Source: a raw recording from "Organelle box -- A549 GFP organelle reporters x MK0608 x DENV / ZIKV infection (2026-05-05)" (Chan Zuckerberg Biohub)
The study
Live A549 human lung adenocarcinoma cells carry one GFP organelle marker and one mCherry virus reporter, and are imaged in 3D every 6 h on a spinning-disk confocal. Wells combine MK-0608, an inhibitor of viral genome replication, or its solvent DMSO with no infection or infection by dengue or Zika virus.

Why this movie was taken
It is one of 16 fields of the uninfected, 30 µM MK-0608 condition, a drug control beside uninfected DMSO (E2) and Zika-infected DMSO (E4) wells. Top left: GFP-SEC61B, endoplasmic reticulum. Top right: label-free phase, one plane. Bottom left: mCherry pAL17, a Zika translocation sensor; from general knowledge, such sensors sit in the endoplasmic reticulum and enter the nucleus when cut by viral protease. Bottom right: merge, GFP green, mCherry magenta. Four frames at 0, 6, 12 and 18 h after the first; 0.353 µm per pixel. GFP is a maximum projection that may miss part of the cells' depth. Contrast is fixed, with gamma 0.7; bright parts can saturate. Bleaching, drift and focus are uncorrected. Cells can move, divide or detach unseen between frames.

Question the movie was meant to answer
Without virus but with the drug, what do the cells, their endoplasmic reticulum and the sensor look like over 18 h?

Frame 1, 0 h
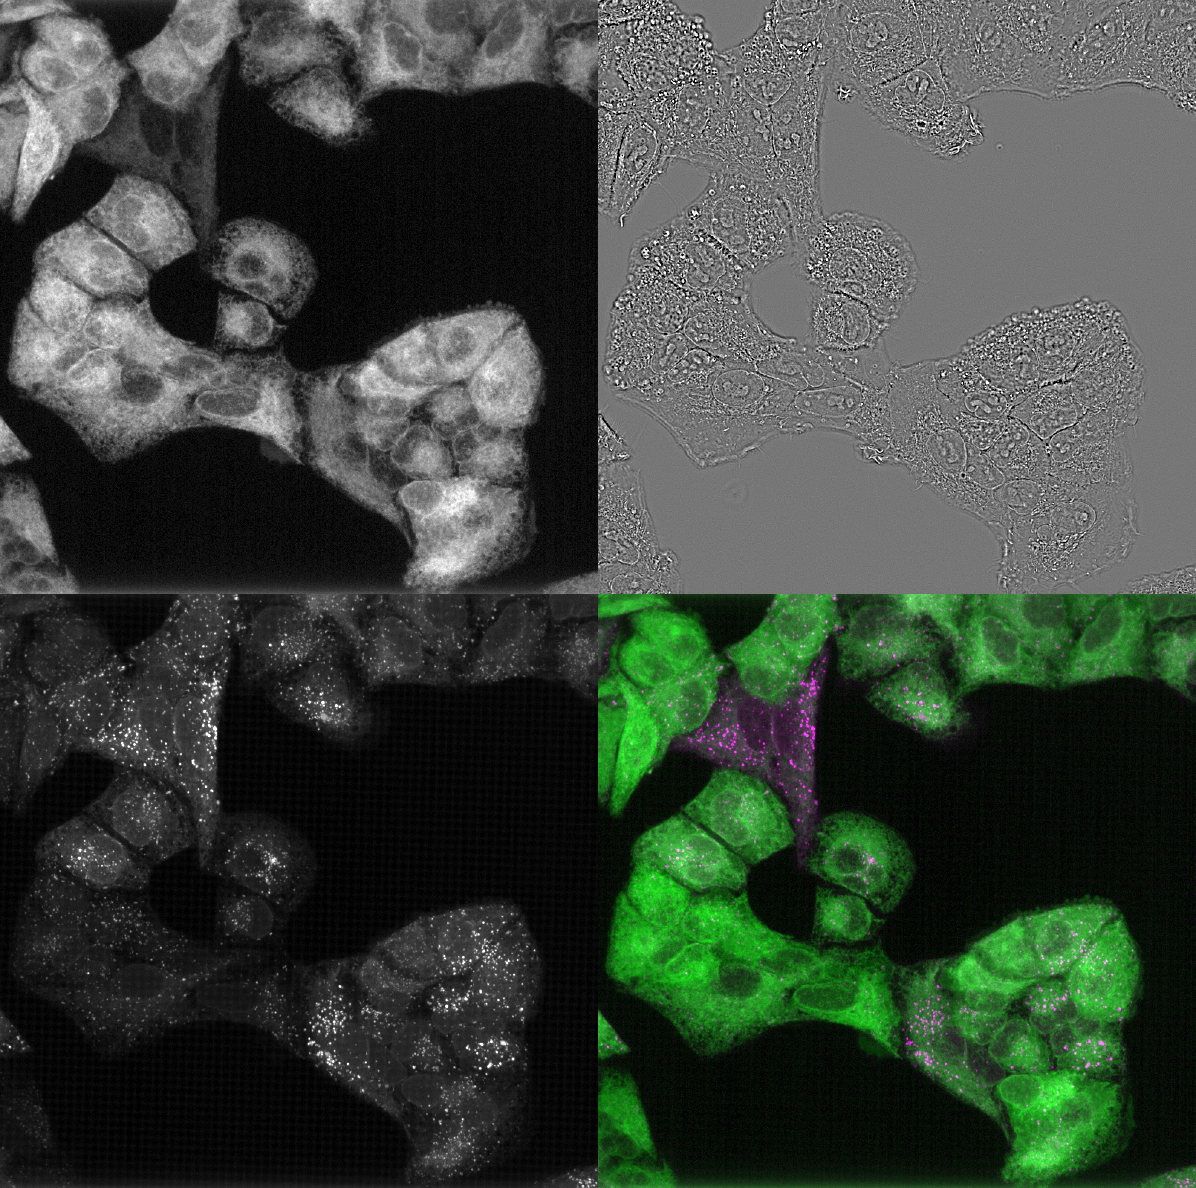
These A549 lung carcinoma cells are growing as flat epithelial islands with open ground between them, and at this first time point they look healthy. Phase shows spread margins, intact nuclei with nucleoli and granular cytoplasm. One island edge is crowded with round vesicles or surface blebs, but the cells there keep smooth nuclear rims and ordinary ER, so dying is unlikely. SEC61B, a subunit of the channel that passes new proteins into the endoplasmic reticulum (ER), outlines nuclear envelopes, packs densely around nuclei and thins into a looser mesh at free edges: ordinary ER architecture, without the strong juxtanuclear remodelling flaviviruses are known to cause.

MK-0608 is a nucleoside analogue known to stop viral RNA polymerases. Without virus it has no intended target, so this well asks whether the drug alone disturbs cells, ER or sensor. With no viral protease, the sensor should stay uncut and out of nuclei. Indeed, nuclei are dimmer in mCherry than the cytoplasm around them, typically about 0.8 of it. A faint diffuse signal traces some nuclear envelopes, as expected for a sensor held in ER membrane, and accompanies many bright puncta. These are probably lysosomes or autophagic bodies holding acid-resistant mCherry, though sensor aggregates are possible.

Expression varies between cells: a wedge-shaped pair bridging two islands has weak SEC61B but abundant sensor puncta, suggesting that the two transgenes vary independently. That spread is the baseline against which later changes must be judged.

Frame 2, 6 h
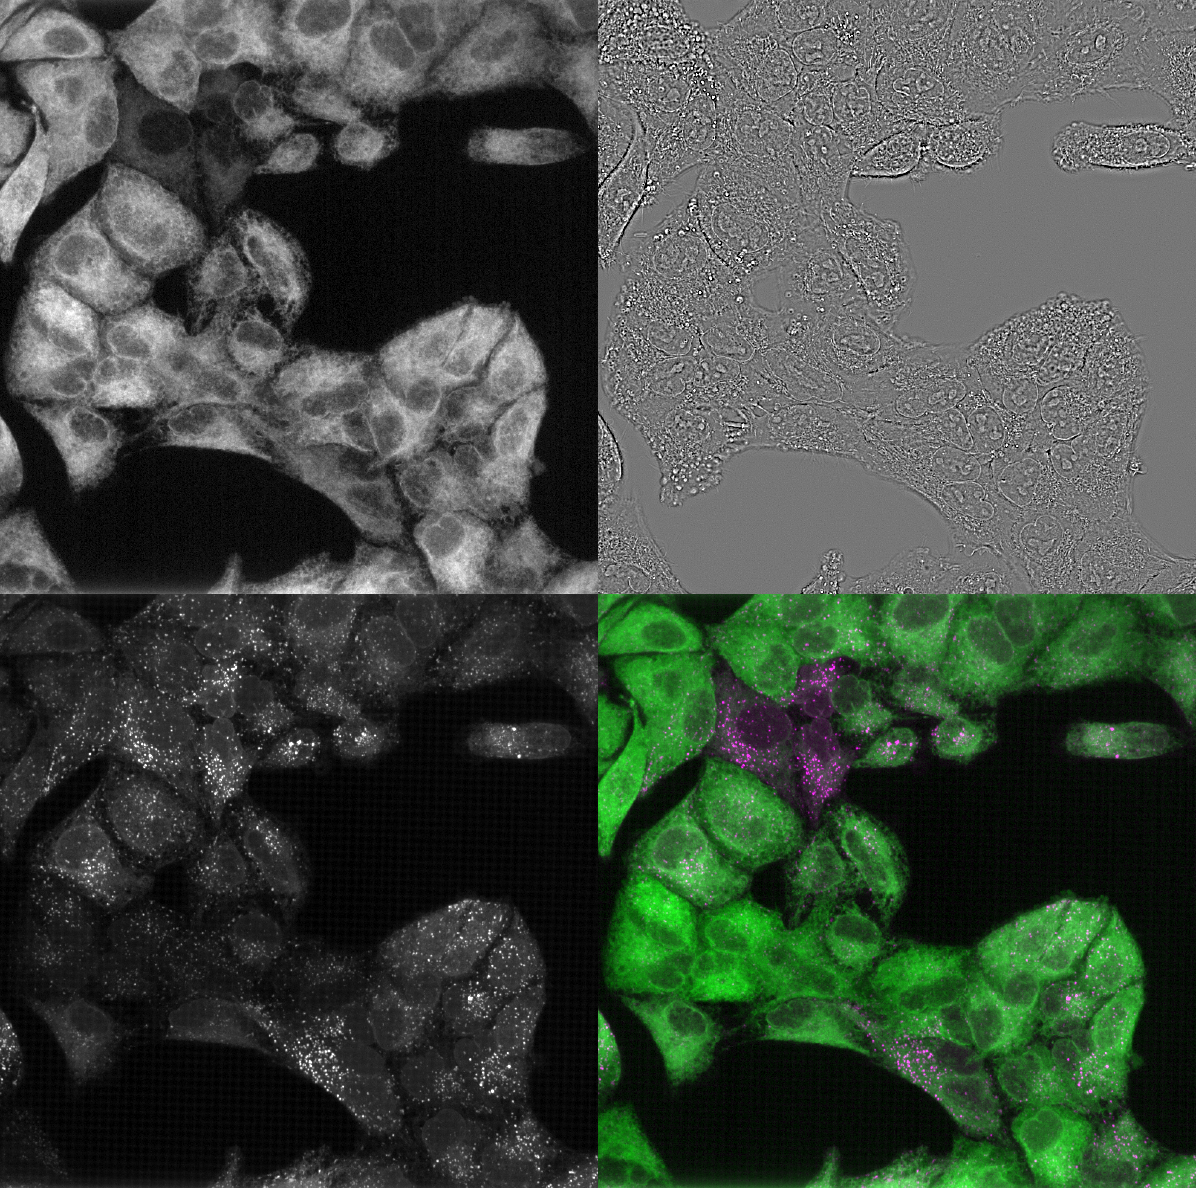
The cells keep migrating and rearranging, so the drug has not paralysed them. Open ground falls from about a third to about a fifth of the field. Around the small central gap, cells push in and nearly close it, and their ER follows as lacy SEC61B strands into the new protrusions. The two cells that bordered this gap now appear as three, possibly through division of the larger one, though mitosis was not caught and a neighbour could have moved in. Along the lower free edge, a once broad, fan-shaped margin has narrowed to a cell pulling away from its neighbour, leaving thin tethers. An elongated cell now sits alone in the upper open ground, and others approach from below. Near where a single ruffling cell led the upper margin, two compact, thick cells now meet at a narrow point, each with a bright cluster of sensor puncta; they could be new daughters or two cells that have retracted.

SEC61B still outlines nuclear envelopes and shows no obvious swelling or collapse; sharper nuclei may reflect flatter cells or focus. The weak-SEC61B pair has shortened its wedge and now shows three nuclei, two of them small and close together, so one cell has probably divided. The group keeps its sensor puncta, supporting stable cell-to-cell differences in expression. Nuclei remain without strong mCherry filling, as expected without viral protease.

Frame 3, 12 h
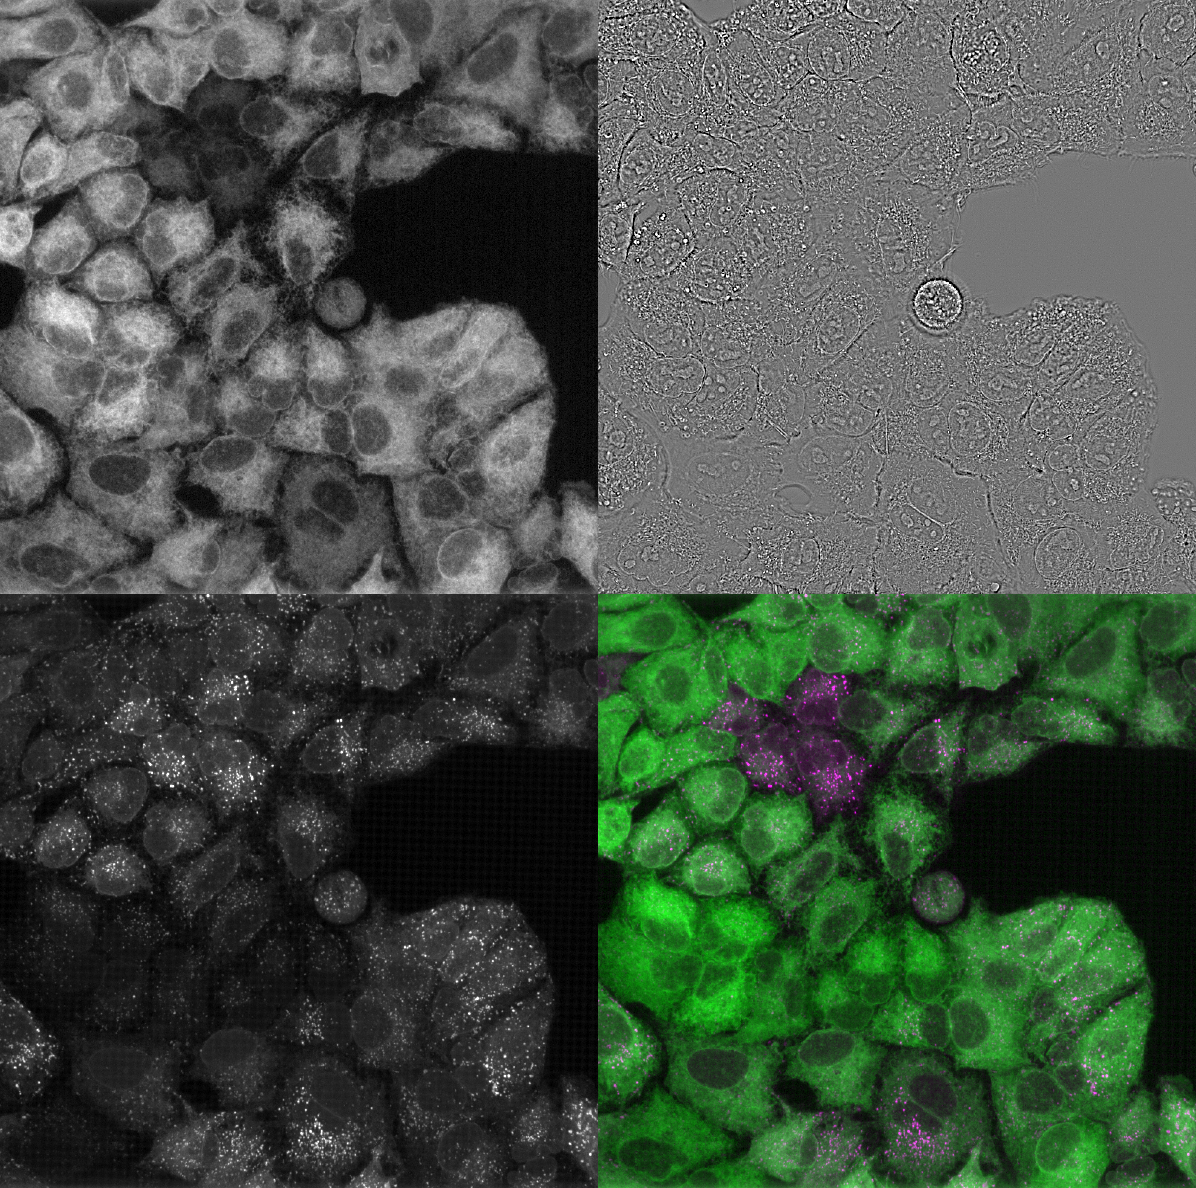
The epithelium closes much of its open ground as cells crawl in, spread and divide, leaving about a tenth of the field bare. Broad, flattened cells now fill nearly all the lower gap, the small central hole is gone, and the cell isolated in the upper open ground has apparently been taken into the advancing margin. Where two large cells sat on the left, four smaller ones now cluster, and the weak-SEC61B group has gone from about three cells to about four. Both groups keep their sensor puncta, as expected if daughters inherit expression level and puncta, though immigration is possible.

At the free edge one cell has rounded into a smooth sphere about 18 µm across, probably for mitosis: its SEC61B shows no clear nuclear rim, and an irregular central zone is dim in SEC61B and somewhat dim in mCherry, as condensed chromosomes would be. Detachment or early death is not excluded. Its diffuse mCherry need not mean sensor cutting: the sensor is not concentrated in a nucleus, and rounding thickens the cell. Near the upper border a second cell, still attached, has lost its smooth nuclear outline. Its ER surrounds and crosses dark lobes that exclude both markers, probably another mitotic figure.

Elsewhere SEC61B still forms nuclear rims and lacy peripheral ER, and spread cells' nuclei lack strong mCherry filling. The drug has evidently not blocked migration or, very probably, entry into mitosis.

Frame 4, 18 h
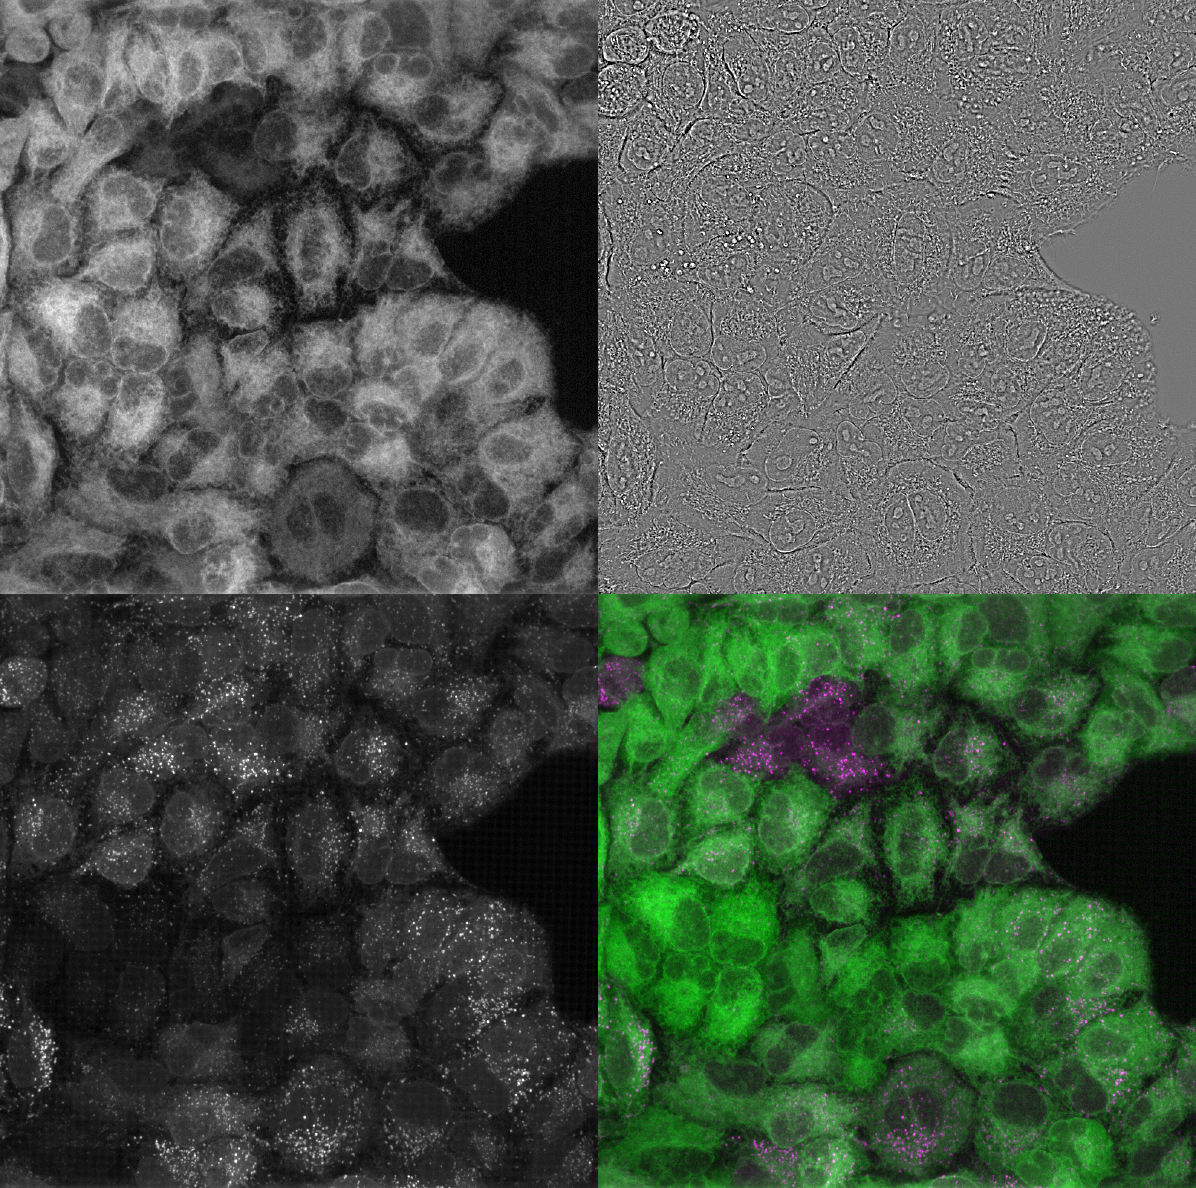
The epithelium is closing its last open ground as its margins crawl inward and cells pack into the narrowing inlet, whose inner end has moved about 34 µm since 12 h. About 20 µm from where the rounded cell sat at 12 h, two small, spread cells now lie side by side with paired nuclei and mirrored clusters of sensor puncta. They are probably its daughters, which favours mitosis over death, although the rounded cell could have detached and been replaced. Where the probable mitotic figure lay near the upper border, a cell now carries two small, rimmed, touching nuclei, consistent with nuclei re-formed after division. The smaller gaps between cells have also filled, and crowded cells look more compact.

Three cells have newly rounded together in the upper left, one with bright diffuse mCherry and puncta over its thick body. Mitosis, crowding or early death could each explain them; they show no obvious fragmentation.

The weak-SEC61B cell near the bottom has drawn in its angular edges to a rounder outline while its two nuclei stay together, so it is probably binucleate. Lobed or multiple nuclear profiles appear in other cells too, and also in drug-free DMSO fields, so the drug is not needed for them, though it could change how often they occur.

SEC61B keeps its nuclear rims and lacy periphery. The weak-SEC61B group keeps its sensor puncta, and spread cells still lack strong nuclear mCherry filling. Over 18 h, the drug alone produces no obvious ER collapse, sensor translocation or widespread death; subtler slowing of growth cannot be excluded.

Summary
A549 cells form a motile, dividing epithelium. Cells at free edges crawl into open ground, division supplies more cells, and the ER, marked by SEC61B, is reshaped as each cell spreads or is crowded. At 0 h, flat islands surrounded wide gaps, about a third of the field. By 6 h, lacy ER extended with cells pushing into the small central gap, while one broad margin narrowed into a retracting cell. By 12 h, that gap had closed and broad cells filled nearly all the lower one. One cell rounded at the free edge and was followed at 18 h by two small cells nearby, probably its daughters; a second probable mitotic figure near the upper border was followed by a cell with twin nuclei. By 18 h only one inlet remained open, about 4% of the field, cells were more tightly packed, and three had newly rounded for an unknown reason. Nuclear rims of SEC61B persisted in spread cells. The sensor stayed in cytoplasmic puncta and a faint diffuse signal, without strong nuclear filling in spread cells, as expected without viral protease. A weak-SEC61B, puncta-rich group grew from two cells to about four, consistent with inherited expression levels.

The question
With drug and no virus, the cells keep spreading, crowding and very probably dividing. Their ER keeps its nuclear rims and lacy periphery, and their sensor stays largely outside nuclei: nuclear mCherry is about 0.8 of the surrounding cytoplasm at every time point. Sister fields help. Another field of this well shows cells pinched in two, as in cytokinesis, at 0 and 18 h. Two uninfected DMSO fields show similar gap closure, ER, puncta and the same nuclear-to-cytoplasmic ratio. In a Zika-infected DMSO field, mCherry fills many nuclei from 6 h and SEC61B gathers into dense masses, so the sensor works and the changes missing here would have been visible. A few fields and one well per condition still cannot exclude slower growth, mild ER stress or rarer nuclear changes. There is no pre-drug frame, six-hour intervals hide brief events, and signal from above and below nuclei makes faint nuclear mCherry hard to judge.

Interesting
First, mCherry puncta persist in cells with very different SEC61B levels, and appear without drug too. Lysosomal or autophagic turnover of the sensor seems likely, but aggregation is possible; I am moderately sure. LysoTracker or LAMP1 co-imaging and bafilomycin would separate them.

Second, the large weak-SEC61B cell near the bottom has two closely apposed nuclear profiles at 12 and 18 h, and other cells have lobed or multiple profiles. Failed cytokinesis, fusion or ordinary A549 aneuploidy could explain this. DMSO fields show such nuclei too, so the drug is not required, but its effect on their frequency is uncounted. Dense time-lapse with DNA and membrane labels, counted against DMSO, would test it.

Third, the inner end of the concave inlet advances about 80 µm in 18 h, while the rounded right-hand margin of the lower island advances only about 5 to 8 µm. In other epithelia, concave edges favour purse-string contraction with sheet-like ER, and convex edges favour crawling with tubular ER (PMC12527913). A similar mechanism here is a guess, since crowding, division or cells meeting from both sides could also drive closure. Live actin imaging, myosin inhibition, single-cell tracking and ER shape measured against edge curvature would discriminate.

